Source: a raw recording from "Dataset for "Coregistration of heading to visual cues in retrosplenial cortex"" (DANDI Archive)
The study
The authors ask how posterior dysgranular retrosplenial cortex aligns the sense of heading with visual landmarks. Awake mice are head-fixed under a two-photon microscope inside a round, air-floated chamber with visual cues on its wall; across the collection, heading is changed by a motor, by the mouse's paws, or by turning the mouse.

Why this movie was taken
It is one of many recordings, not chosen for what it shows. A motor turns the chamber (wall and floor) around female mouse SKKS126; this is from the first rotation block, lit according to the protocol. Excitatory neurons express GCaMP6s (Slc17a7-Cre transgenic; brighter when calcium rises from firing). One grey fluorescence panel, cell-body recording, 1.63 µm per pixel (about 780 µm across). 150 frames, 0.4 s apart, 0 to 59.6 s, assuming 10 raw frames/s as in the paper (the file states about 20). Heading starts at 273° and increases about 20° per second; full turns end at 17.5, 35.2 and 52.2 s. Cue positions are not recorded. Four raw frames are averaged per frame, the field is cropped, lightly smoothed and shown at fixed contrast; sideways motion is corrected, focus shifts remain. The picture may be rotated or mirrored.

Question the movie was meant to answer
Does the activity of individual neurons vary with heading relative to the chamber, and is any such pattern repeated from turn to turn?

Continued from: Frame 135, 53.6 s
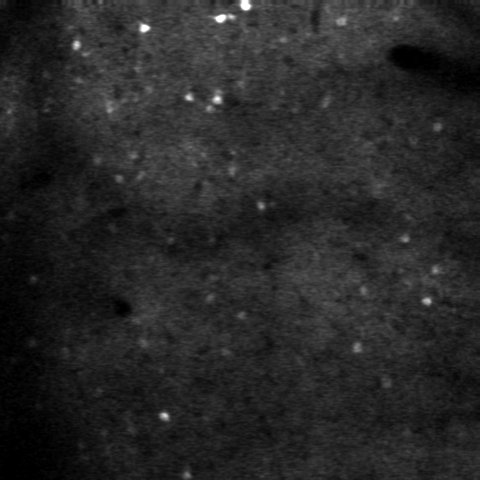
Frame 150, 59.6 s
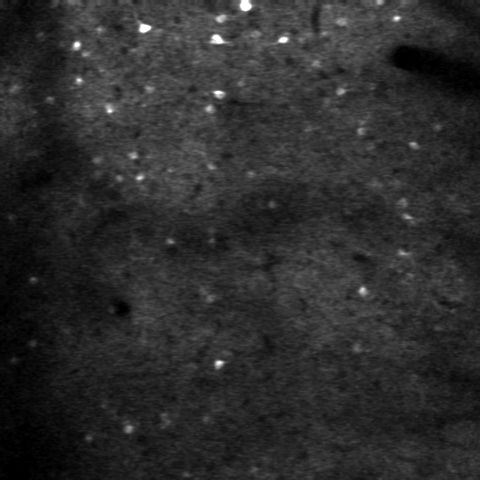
Firing passes through another ordered set of neurons as the fourth turn goes from about 305° to 71°. The lower left-hand neuron jumps from dim to very bright by 55.6 s (about 347°), stays active about three seconds, then fades. The same neuron became strong near 31°, 356° and 356° in the three earlier turns, so its onset falls within about 45° in four passes, the clearest single-cell repeat here. It also fired at other headings in the second turn, so its tuning would not be narrow. A lower central neuron rises from about 330° and is very bright by 56.8 s (about 14°). It was active near these headings in the second and third turns but silent there in the first.

In the central close pair, brightness moves from one cell to the other by 55.6 s, and a neuron above brightens only briefly near 25°; both favour separate firing. From 58.4 s (about 47°) several upper neurons brighten, and three of them, including the one near the upper border, also joined the burst near 47 to 65° one turn earlier. The unlabelled texture shows no step then, so this looks more like returning activity than tissue motion, although slow drift could still contribute. The movie supports sparse sequential activity with some matched repeats, but more turns in one plane are needed to establish heading tuning.

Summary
From other work, dysgranular retrosplenial neurons combine visual landmarks with head-direction input, so as landmarks turn past a fixed head, different neurons should be driven in turn. Throughout this movie, firing passes between small groups of excitatory neurons. In the first turn (0 to 17.5 s), some respond briefly, while two left-hand neurons about 146 µm apart become strong by 5.6 s; one fades from about 13 s, the other from about 17 s. In the second turn, separate neurons rise in sequence between 20.4 and 24.8 s, and others between 27.2 and 30.0 s. In the third, a sequence from 37.2 to 41.2 s is followed by a joint burst of about a dozen mostly upper neurons near 42 s, and the active set thins by about 49.6 s. In the fourth, another sequence begins near 55 s. Abrupt tissue shifts replace many cells at 12.4 to 14.0, 24.8, 36.8 and 52.8 s. The diffuse glow falls by about a fifth near 24 to 25 s and jumps back with the shift at 36.8 s, so depth probably contributes to it.

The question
Partly. Individual neurons vary separately with time as heading changes, and activity shows a modest repeat between some turns. Across 177 cells, heading profiles correlate best near matching headings for turns 1 and 2 (about 0.16 to 0.2) and for turns 3 and 4 (0.25), against about −0.1 or lower 60 to 90° away. For turns 2 and 3, separated by the shift at 36.8 s, the match is absent (−0.03) and is better about half a turn away (0.1). The same mouse with a nearly still chamber shows no once-per-turn recurrence. The best single cases are the lower left-hand neuron, whose onset falls between about 347° and 31° in all four passes, and a neuron near the upper border, bright near 300° in all four and again near 50 to 160°. These were picked after the fact, and only about 8% of cells individually exceed chance over three turns. The lower central neuron is weaker: active near 0 to 40° in turns two to four, it was silent there in the first. Constant speed, few turns, depth shifts and unrecorded behaviour mean that tuning is suggested, not established.

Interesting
1. Some neurons respond at two headings roughly half a turn apart, such as the upper-border neuron and one beside the ring-like pair in turns one and two. This might reflect bidirectional cells, known from dysgranular retrosplenial cortex (PMC6055052), similar opposite cues, or a rhythm of about nine seconds. I am unsure which. Changing the rotation speed, or removing one cue, would separate them.

2. Neighbouring neurons fire separately. In the central pair about 18 µm apart, brightness passes from one cell to the other between 8 and 10 s and again between 53.6 and 55.6 s without an abrupt shift. I am fairly confident. By contrast, a left-hand cell that appears at 12.4, 25.2 and 37.2 s follows tissue shifts, so it is poor evidence. Volumetric imaging would settle such cases.

3. Some activity far outlasts GCaMP6s decay, as in the upper of the two left-hand neurons from 5.6 s to about 17 s. Repeated firing is likely; broad landmark drive, recurrent activity or arousal could cause it. Stopping rotation or turning in darkness, while tracking pupil and running and adding a calcium-independent red marker for depth, would test this.

